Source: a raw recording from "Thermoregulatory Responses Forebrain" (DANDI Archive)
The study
The authors image the forebrain of head-fixed larval zebrafish by two-photon microscopy, one plane at a time, while a laser warms the fish in a random wave and the tail is tracked.

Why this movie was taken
It is one of many recordings, not chosen for its content, made to sample activity plane by plane. The fish is 5 days old and pigment-free (mitfa -/-). One horizontal plane (25 of 30) of the dorsal forebrain is shown; neighbouring midbrain, autofluorescent skin and eyes may be in view. Left: green, nuclear GCaMP6s in nearly all neurons, slowly brighter with activity; magenta, a still mean image of vglut2a:mCherry (glutamatergic neurons). Right: GCaMP6s rise above each pixel's 30th percentile, noise-scaled; speckle is photon noise and edges can flash with movement. 150 frames cover 0-250 s, about 1.7 s apart (four raw frames averaged, then smoothed). Pixels are 1 µm. No motion or bleaching correction. Temperature (°C): 28.1 at 28 s, 26.7 at 40 s, 27.5 near 70 s, 25.3 at 120 s, 27.5 at 148 s, 26.2 at 184 s, 28.6 at 220 s, 26.0 at the end. Tail movements (s): 38, 55-56, 77, 96, 105, 120, 130, 134, 143, 146-149, 211, 217-220.

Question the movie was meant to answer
Does neuronal activity in this plane change with temperature or tail movements, and if so where and when?

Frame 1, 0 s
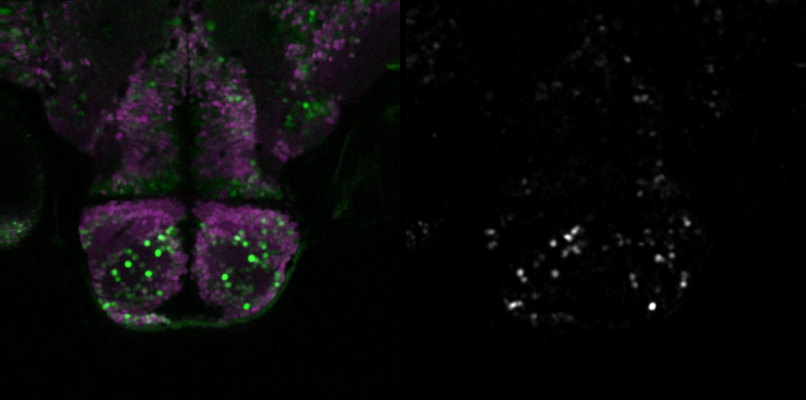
This is the forebrain of a larval zebrafish, nose toward the two rounded telencephalic lobes. A furrow separates these from midline diencephalon, probably habenula or thalamus, flanked farther back by what is probably the optic tectum. In each lobe, vglut2a:mCherry marks a dense rind of glutamatergic neurons around a core rich in neuropil, where nuclear GCaMP6s cannot report. The scattered bright core nuclei show little mCherry, so they may be inhibitory, though absence of this marker doesn't prove it.

In other larval zebrafish work, noxious heat activates trigeminal sensory neurons (PMC10071644), and milder warming and cooling are thought to reach forebrain circuits through the hindbrain and help select swimming behaviour. Here, the fluctuating warmth tests whether these neurons follow temperature, its rate of change or the tail movements. Nuclear calcium is slow: a nuclear GCaMP3 took about 1.5 s to half-rise and 2 s to half-decay (PMC4244806).

Before the first listed tail movement, activity is sparse and uneven. A few dozen telencephalic nuclei sit above their own low baseline, including a cluster near the midline of one lobe and one intense cell toward the front of the other. Weaker signal is scattered through the diencephalon on both sides, while the tectum is mostly quiet. Many neighbours remain dark, suggesting spontaneous individual firing rather than a shared response, but one frame cannot show whether calcium is rising or decaying.

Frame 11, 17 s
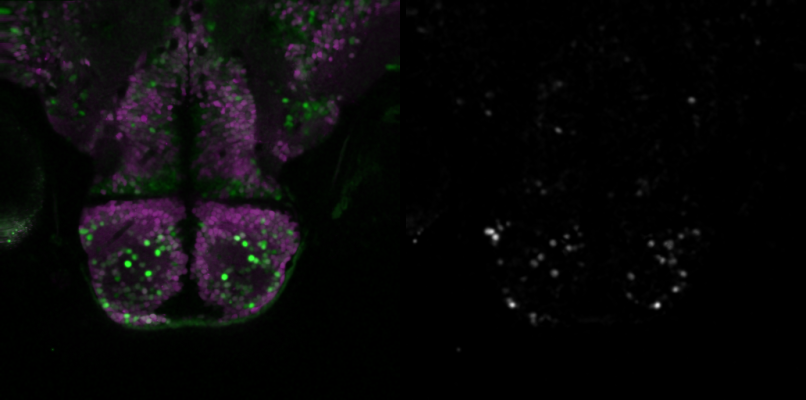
Telencephalic neurons are taking turns firing, with no shared wave. The cluster near the midline of one lobe was mostly decaying from earlier activity: its nuclei dim over the whole interval. In the other lobe, one lateral nucleus rises within 3 s and stays active to 17 s, while the cell beside it falls by 5 s and fires again near 13 s. Near that lobe's front, the intense cell decays after about 7 s, then an immediate neighbour lights up by 12-13 s. Both appear side by side at 12 s while other nuclei hold position and the surrounding skin signal is steady, so this is probably a handover between two cells and not tissue movement. In the opposite lobe, two posterolateral nuclei, dim at 10 s, climb together from 13 s to a peak at 17 s, perhaps through common input. The scattered diencephalic signal fades by about 10 s, apart from one neuron that rises slowly to a peak at 12 s and then dims.

No tail movement is listed yet, so movement within this clip cannot explain these events. Their staggered timing fits ongoing spontaneous activity better than a common thermal drive, though the posterolateral pair rises as the fish cools by about 0.4 °C. The early fading might partly be recovery from activity before the clip began, which is a guess.

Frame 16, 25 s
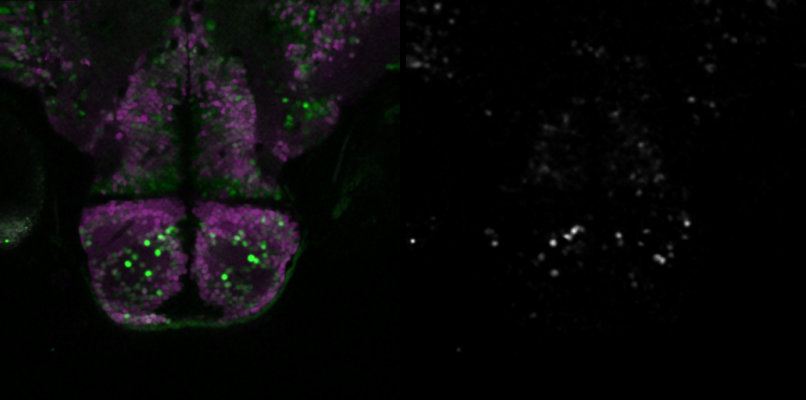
The forebrain shows its first coordinated event here, after the telencephalon quiets. Until 22 s most active telencephalic nuclei dim, and the posterolateral group decays gradually, as expected for slow nuclear calcium after a burst. From about 22-23 s many diencephalic neurons rise weakly on both sides of the midline, and the tissue as a whole brightens by about a tenth. By 25 s they are joined by nuclei in one tectal lobe, a posteromedial cluster in one telencephalic lobe, and several nuclei in the other.

The near-simultaneous rise across regions suggests a shared input. Temperature has climbed about 1 °C since 20 s, and no tail movement is listed until 38 s, so rapid warming is a plausible driver and swimming is not. A spontaneous arousal shift or visual input could do the same, and one coincidence cannot separate them. A spot at one eye's edge also brightens at 23 s, so a small eye movement is possible. Focus drift alone fits poorly, because the fine pattern of inactive tissue hardly changes while the diencephalon brightens broadly.

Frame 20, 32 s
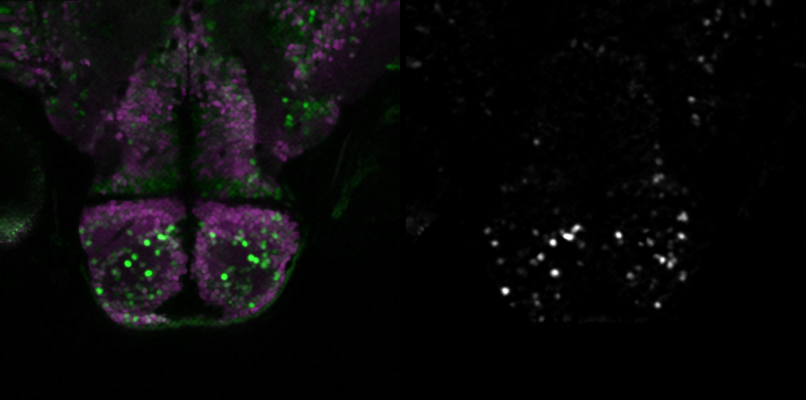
The coordinated event has moved forward: the telencephalon keeps recruiting neurons while the diencephalon lets go. The weak, widespread diencephalic rise fades by about 29-30 s, leaving mainly a few lateral nuclei near the furrow on one side. In the telencephalon, the posteromedial cluster brightens through 29 s and then holds, while new cells join in both lobes. One nucleus at the anterolateral rim is faint at 29 s and intense by 30 s, and a front nucleus in the opposite lobe follows at 30-32 s. The active set now reaches into the glutamatergic rind, though these cells' own identity is unconfirmed.

The diencephalic signal fades around the 28 s temperature peak, as a response to warming rate might, whereas telencephalic recruitment continues past it, fitting sustained or accumulated warmth, or early cooling. Spontaneous state change remains possible. Front skin signal falls by about a quarter, and the fine pattern of quiet tissue changes modestly, so a small shift in depth may help some nuclei appear. The single nucleus that turns intense within one frame, with its surroundings nearly unchanged, is better explained by firing. No tail movement is listed before 38 s.

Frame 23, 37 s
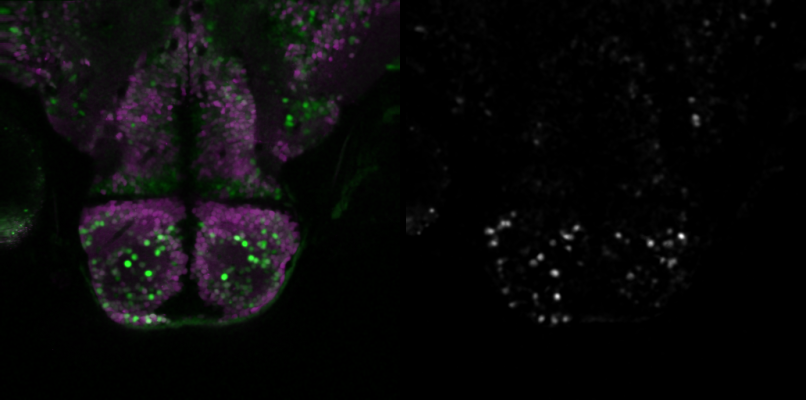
The telencephalon is exchanging one active set for another as the fish cools from its 28 s peak. The neurons recruited earlier are letting go: the posteromedial cluster dims step by step, the intense anterolateral nucleus is faint by 35-37 s, and the opposite lobe's front nucleus fades too. The lateral diencephalic nuclei near the furrow also weaken. These gradual declines fit nuclear calcium clearing after firing has slowed.

Meanwhile, in the lobe with the posteromedial cluster, a posterolateral group rises from 34 s, along with a nucleus in the front core and a few at the front rim. In the opposite lobe, some posterior nuclei brighten more modestly. The rim cells lie on an edge prone to shift, but the deeper nuclei rise while neighbours dim in place, so movement is unlikely to explain the exchange.

Cooling could suppress the first set and drive the second, but spontaneous turnover fits as well. The next tail movement comes at 38 s, so the late risers might be preparatory, though nothing here shows that.

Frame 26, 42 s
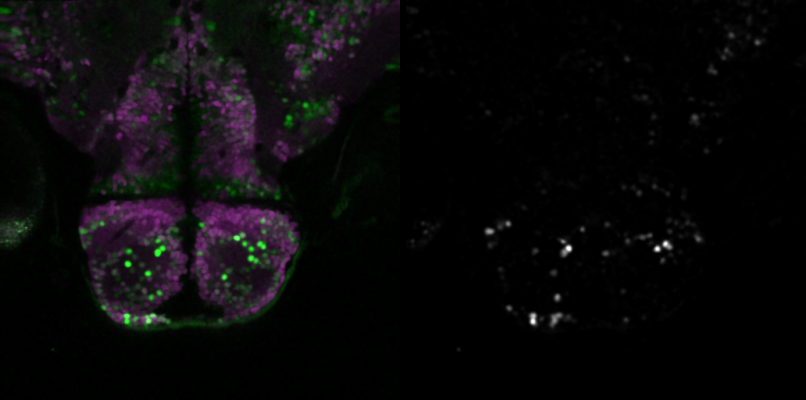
The telencephalon completes a switch to a smaller active set around the 38 s tail movement, but part of this switch may be a change in focal depth. The switch was already under way as cooling began, a few seconds before the movement. By 39 s a posteromedial core nucleus in one lobe is bright, and by 40 s a neighbour joins it while a compact posterolateral group stands out in the other lobe. A pair at the first lobe's front rim also strengthens through 42 s. Earlier-active core nuclei fade stepwise, as calcium clearance would produce. A few tectal nuclei and faint diencephalic nuclei near the furrow also rise by 40-42 s.

Movement-related firing is plausible for the latest risers, as is a response to cooling toward the 40 s minimum, which fits the early start better. However, the pattern barely alters from 40 to 42 s, skin signal at the front of the head brightens by nearly half from 37 to 42 s, and the eye's edge changes. Nuclei keep their positions, which excludes much sideways drift but not a vertical shift, so this single movement cannot separate the explanations.

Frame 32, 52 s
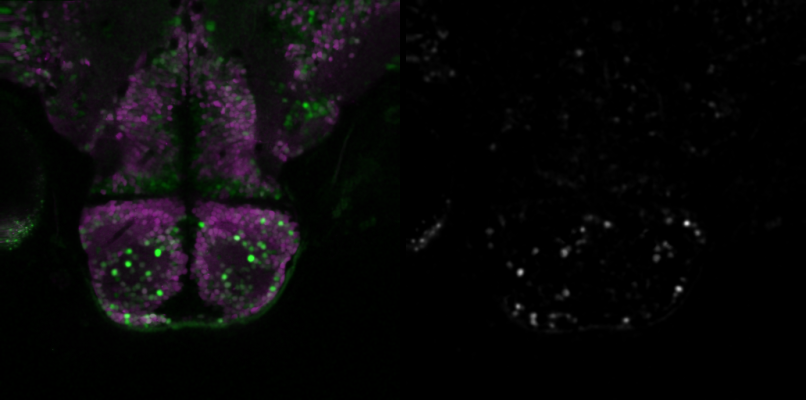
The neurons active after the 38 s tail movement are winding down, and the telencephalon hands over to smaller, staggered groups nearer its outer edge. The posteromedial core pair, the opposite lobe's posterolateral group and the front-rim pair hold until 44 s, then dim over several seconds while staying in place, as nuclear calcium should when firing slows. This makes real transients more likely for these cells than a lasting depth change, though slow settling back could look similar. The active tectal nuclei fade too.

From 45 s, anterolateral rim nuclei rise in both lobes, peak near 47-49 s and mostly weaken. A lateral nucleus in one lobe and a posterolateral one in the other then climb through 52 s. Gentle rewarming could supply shared input, but the staggered peaks suit spontaneous turnover equally well, and rim cells are vulnerable to tissue shift. With no tail movement until 55 s, swimming cannot directly cause these rises. Weak tectal signals on the other side appear at 52 s, too briefly to interpret while the eye's edge is also brightening.

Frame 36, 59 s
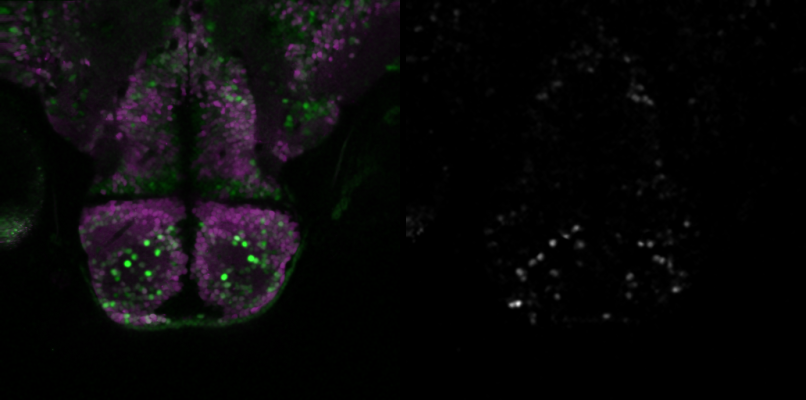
The telencephalon swaps active sets around the 55-56 s tail movement, but the tissue probably also changed depth, so not all of this is firing. The rim neurons that were climbing peak by about 54 s and fade, mostly in place, including the anterolateral and posterolateral nuclei of one lobe; their decline begins by 55 s and fits calcium clearance. From 57 to 59 s, a row of nuclei along the core-rind border of the other lobe and a pair at its anterolateral rim brighten, several core nuclei rise in the opposite lobe, and small diencephalic groups appear on both sides. The row's medial members are the posteromedial cluster that was active at 25-35 s.

Movement-linked input or arousal could recruit cells this broadly. Temperature hardly changes, from 27.1 to 27.3 °C, so warming is a weak explanation for so abrupt a swap. Meanwhile the eye's edge dims, front skin signal falls by about a third, and the fine pattern of quiet tissue rearranges sharply. This reverses the skin change at 38 s, so swimming may dislodge the imaged plane but not always in one direction. Only a rise followed by decay in place, with the plane steady, would favour real responses.

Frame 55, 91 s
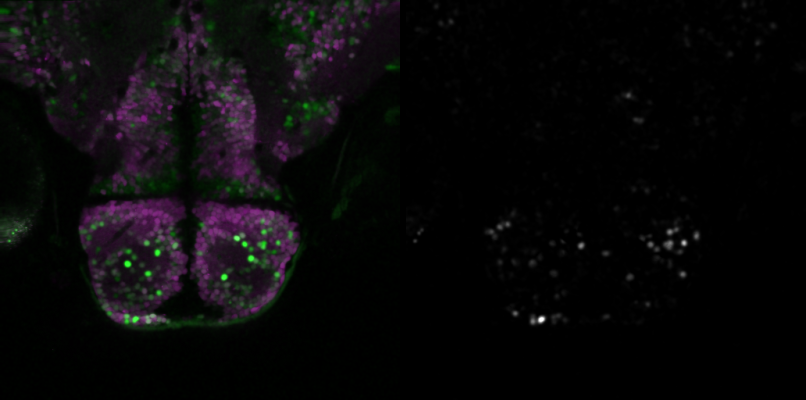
As the fish cools after a 64-80 s plateau near 27.4 °C, telencephalic activity moves into posterolateral neurons, the most convincing change here. From 81 to 91 s, the row along one lobe's core-rind border fades in place. Meanwhile a posterolateral cluster strengthens in the opposite lobe, a smaller group joins on the row's side, and a pair brightens at that lobe's front rim. A front lateral nucleus in the clustered lobe is intense only near 82-86 s, and a diencephalic neuron peaks around 81-86 s. These staggered rises and decays suggest real firing, and cooling may drive the cluster, though spontaneous turnover fits too.

The row itself is ambiguous. Its lateral members are bright at 59-64 s, nearly gone at 69 s, and recovering by 74-77 s, so the 77 s tail movement cannot have brought them back; its most medial nucleus instead peaks at 69 s. Temperature stays within about 0.3 °C throughout. Front skin signal rises by nearly half at 64-69 s and sinks again by 81 s, and quiet tissue changes its fine pattern alongside, so the plane probably alternated between two depths or tilts. No movement is listed near 69 s, so tail movements cannot explain every shift.

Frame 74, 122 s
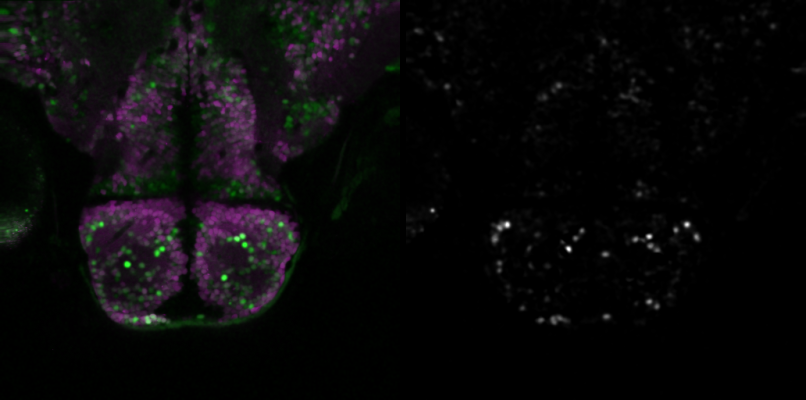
As the fish cools to its 25.3 °C minimum, the telencephalon recruits matching outer neurons in both lobes. By 101-107 s nuclei along both lateral margins rise, and anterolateral cells become intense on each side. In the lobe that held the posterolateral cluster, neighbouring anterolateral nuclei take over from one another by 112 s, then fade by 122 s. Posterolateral corner nuclei strengthen in both lobes by 117 s and stay bright as core nuclei nearer the midline rise. This mirrored timing suggests shared input, perhaps cold-related, but the 96 and 105 s tail movements or a shift in depth could contribute.

The earlier cluster peaks near 102-104 s, just as the first fall to 26.1 °C ends, and largely fades by 112 s while cooling pauses and temperature briefly regains 0.2 °C. Its decline therefore does not count against cold drive, and the corner cells strengthen when cooling resumes. Weak activity spreads through the diencephalon and tectum by 117 s, before the 120 s movement and during the fastest cooling, although streaked signal at 122 s may include motion. Since the diencephalon also rose near the 28 °C peak, warmth alone cannot explain its activity; arousal or changing temperature are possible.

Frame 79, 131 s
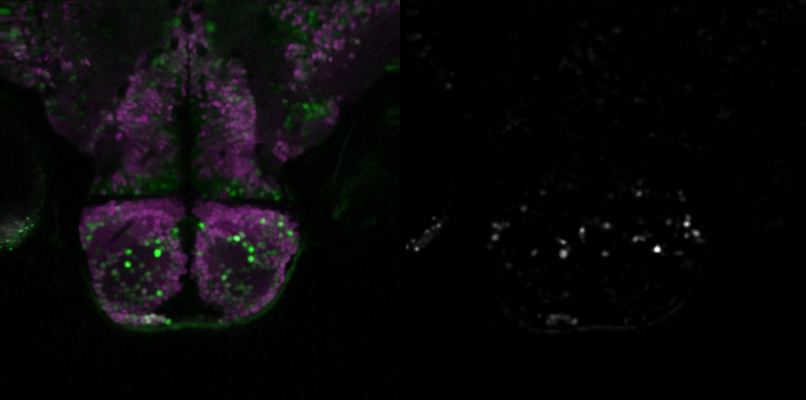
The telencephalon narrows its activity to a few core neurons as the fish begins rewarming, though a depth change may account for part of this. The weak, widespread diencephalic and tectal signal disappears mainly by 126-128 s. Posterolateral corner nuclei dim but persist in both lobes, and a pair near one lobe's front fades over several seconds, as calcium clearance would produce. In that lobe's core, one nucleus climbs from 122 to 128 s and stays intense while its neighbours fade. In the other lobe, a medial core nucleus dims as an adjacent one rises; both are visible at 126-128 s, so sideways drift cannot explain the exchange.

Rewarming could withdraw cold drive from the outer cells, but skin and eye-edge signals strengthen from 126 s, and the pattern barely changes after 128 s. That suggests a shift in depth, here without a listed tail movement at its onset. The 130 s movement brings no clear recruitment by 131 s, although nuclear calcium may still be lagging.

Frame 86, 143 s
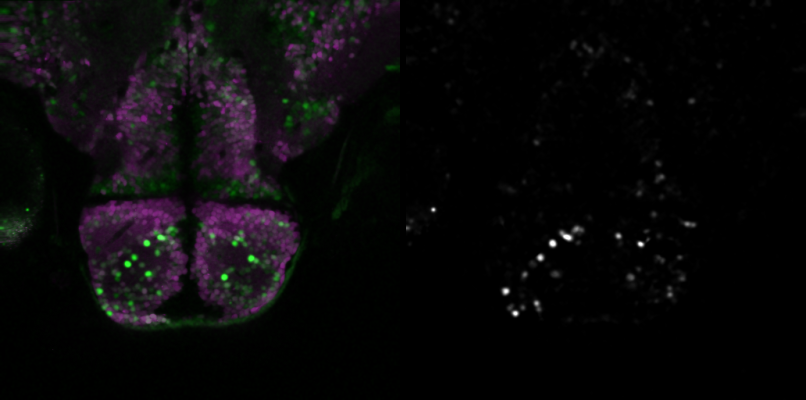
The telencephalon exchanges its active set again, probably through both real firing and a change in focal depth. The core neurons active since rewarming began hold through about 134 s, then fade in place: one lobe's intense nucleus is weak by 139 s and gone by 141 s, when an immediate medial neighbour appears. In the opposite lobe, an anterolateral group rises from 138-139 s, then nuclei along the core-rind border brighten until they form an intense row at 143 s. Lateral diencephalic nuclei behind the furrow rise weakly on one side.

The build-up precedes the 143 s tail movement, which therefore cannot have triggered it; a delayed response to the 134 s movement remains possible. Warming is a stronger candidate: temperature climbs about 1.2 °C in the 7 s before the row is intense. This is the row seen near 30, 59 and 81 s, and each time the fish was at about 27 °C or above. Yet front skin and eye-edge signals fade as the row emerges, and the fine pattern of quiet tissue changes sharply, strengthening the suspicion that its cells partly re-enter the imaged plane, perhaps because heating itself moves the tissue.

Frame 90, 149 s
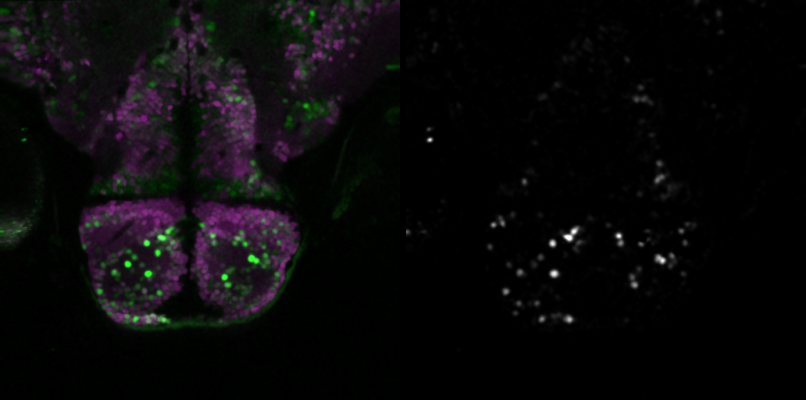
The telencephalon is breaking up the row of active neurons and recruiting others in both lobes during the 146-149 s swimming bout, near the 27.5 °C peak. The row does not act as one unit: its medial nuclei stay bright while its lateral members and the anterolateral rim pair fade. Such selective fading fits calcium clearance better than a uniform depth change, though tilt could mimic it.

In the same lobe, a core nucleus climbs from 144 s, and posterolateral corner and front-rim nuclei emerge from 146 s. In the opposite lobe, a lateral core pair strengthens, and one core nucleus dims as its immediate neighbour rises. Lateral diencephalic nuclei behind the furrow rise modestly and persist, without widespread recruitment.

Movement-linked input is plausible for the later risers, while the core nucleus began before this bout and could reflect the 143 s movement or warmth. An eye spot also cross-fades into two others, so the eye probably moved, and temporal smoothing may make abrupt tissue shifts look gradual.

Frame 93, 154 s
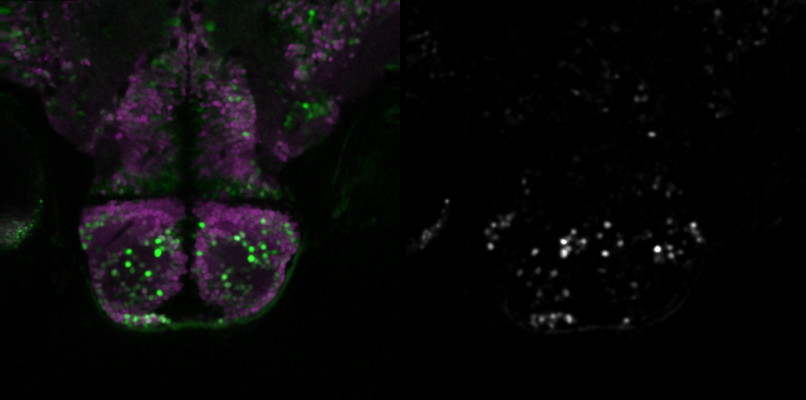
The telencephalon replaces most of its active set just after the swimming bout and the 27.5 °C peak, but a return to another focal depth probably explains part of this. In the row's lobe, the remaining medial row nuclei and the core nucleus that climbed from 144 s fade in place, while nuclei beside the row brighten from 151-153 s. The opposite lobe's lateral core pair dims as the cell just behind it becomes intense, and a medial core nucleus emerges. Corner groups strengthen in both lobes, along with the front rim and one diencephalic neuron.

Delayed movement-linked firing could recruit these cells. So could cooling, which has already taken about 0.8 °C since 149 s. However, the front skin outline and eye edge strengthen in step with the exchange, reversing their fading when the row appeared. That makes the row's loss less secure as calcium clearance than I suggested at 149 s. With no tail movement until 211 s, the newcomers can be tested: decay while the skin signal holds would favour real transients.

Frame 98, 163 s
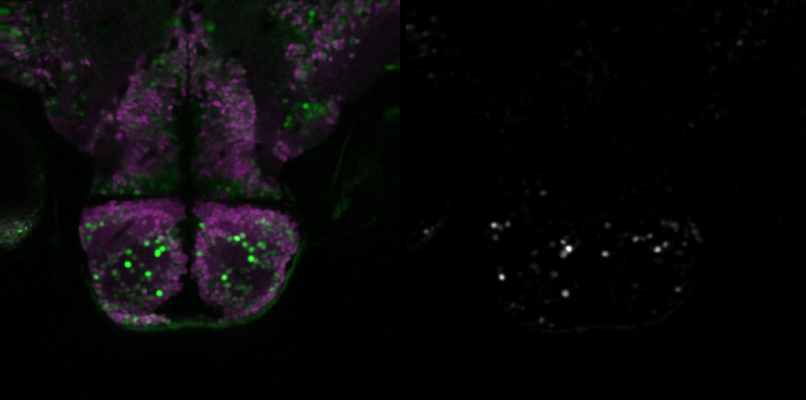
The telencephalon is winding down as temperature bottoms out near 26.2 °C at 156-158 s and begins to recover, though a few neurons still fire in turn. The front-rim group dims from 156 s and is nearly gone by 159 s, while the isolated diencephalic neuron and weak tectal signals also fade. In the lobe with that rim group, a core nucleus beside the silent row stays intense at 158-161 s while its immediate neighbour dims from 156 s, then weakens itself. In the other lobe, the intense lateral core nucleus and the medial one hold until about 158-159 s and decline in place, while a short chain near the posterior core-rind border brightens from 156 s and wanes by 163 s.

These staggered rises and decays fit real calcium transients. However, skin and eye-edge signals also weaken, so the test I proposed at 154 s is not clean for the broad losses. With no swimming since 149 s, tail movement cannot directly trigger the late risers, including a lateral-margin nucleus emerging from 158 s. The preceding fast cooling could, with the wind-down following as warming resumes; spontaneous turnover fits too. No wide recruitment marks this small thermal minimum.

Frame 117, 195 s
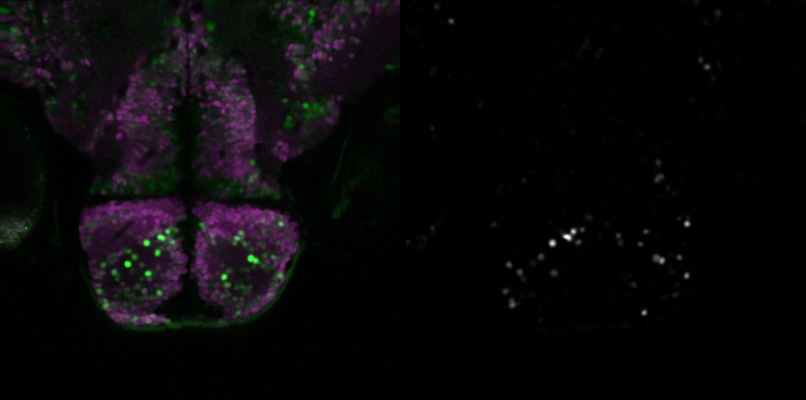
The telencephalon alternates between the row and its cool-phase neighbours as temperature rises, falls and rises again. As the fish warms to 27.0 °C at 168 s, the core nuclei beside the row and the lateral-margin nucleus fade, and row members return weakly from 164 s, peaking at 169-173 s. As it cools, the row dims through 178 s and is gone by 185 s, while the cool-phase core nuclei return in both lobes.

Near the 184 s minimum, front-rim nuclei brighten in the row's lobe and posterolateral corner and margin cells brighten in the other. Most rim cells fade by 190 s as an anterolateral neighbour becomes intense. This local exchange suggests real firing, perhaps linked to the thermal turning point, though edge motion could contribute.

By 195 s, at 27.3 °C, the row is intense again, with anterolateral cells in its lobe, opposite margin cells and a few lateral diencephalic nuclei. No swimming has occurred since 149 s, so movement cannot trigger any of these switches, whereas each follows temperature within a second or two. Quiet tissue keeps a nearly constant fine pattern and skin signal changes only slightly, so a large change of plane is less likely here than at 59 or 143 s. A response to warmth is the best case yet, though so short a lag is surprising for nuclear calcium, and a small heat-driven shift remains possible.

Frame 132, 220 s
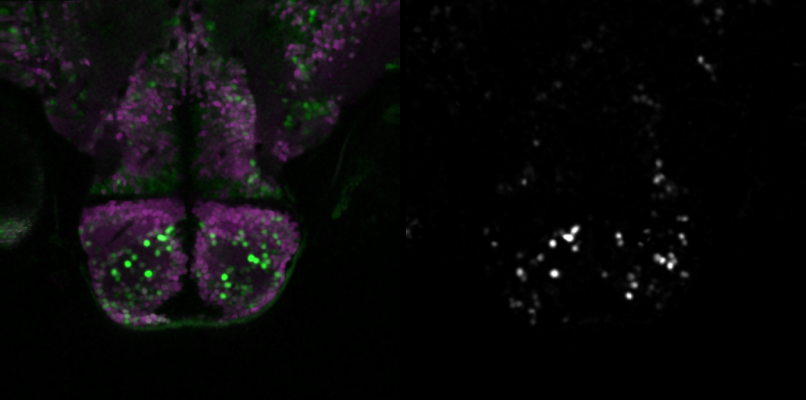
The forebrain broadens its activity as the fish warms to 28.6 °C and swims, giving the strongest case so far for a warmth- or arousal-linked response. The core-rind row persists throughout, dipping slightly near 208 s, and strengthens with a core nucleus beside it by 220 s. In the opposite lobe, lateral core and margin cells brighten together, as do lateral diencephalic nuclei on both sides and some tectal cells. The rise begins weakly at 215 s, before the 217-220 s bout, so that bout cannot explain its start, though the 211 s movement might.

Neurons at the row lobe's anterolateral rim fire in turn: one is intense at 208 s, its medial neighbour by 211 s, and both fade by 220 s. The opposite front core nucleus is also bright before the 211 s movement.

Because the row stays visible, alternation between two depths explains this recruitment poorly, though a small shift remains possible. It echoes the 25 s event near 28 °C, which had no swimming, favouring heat without proving it.

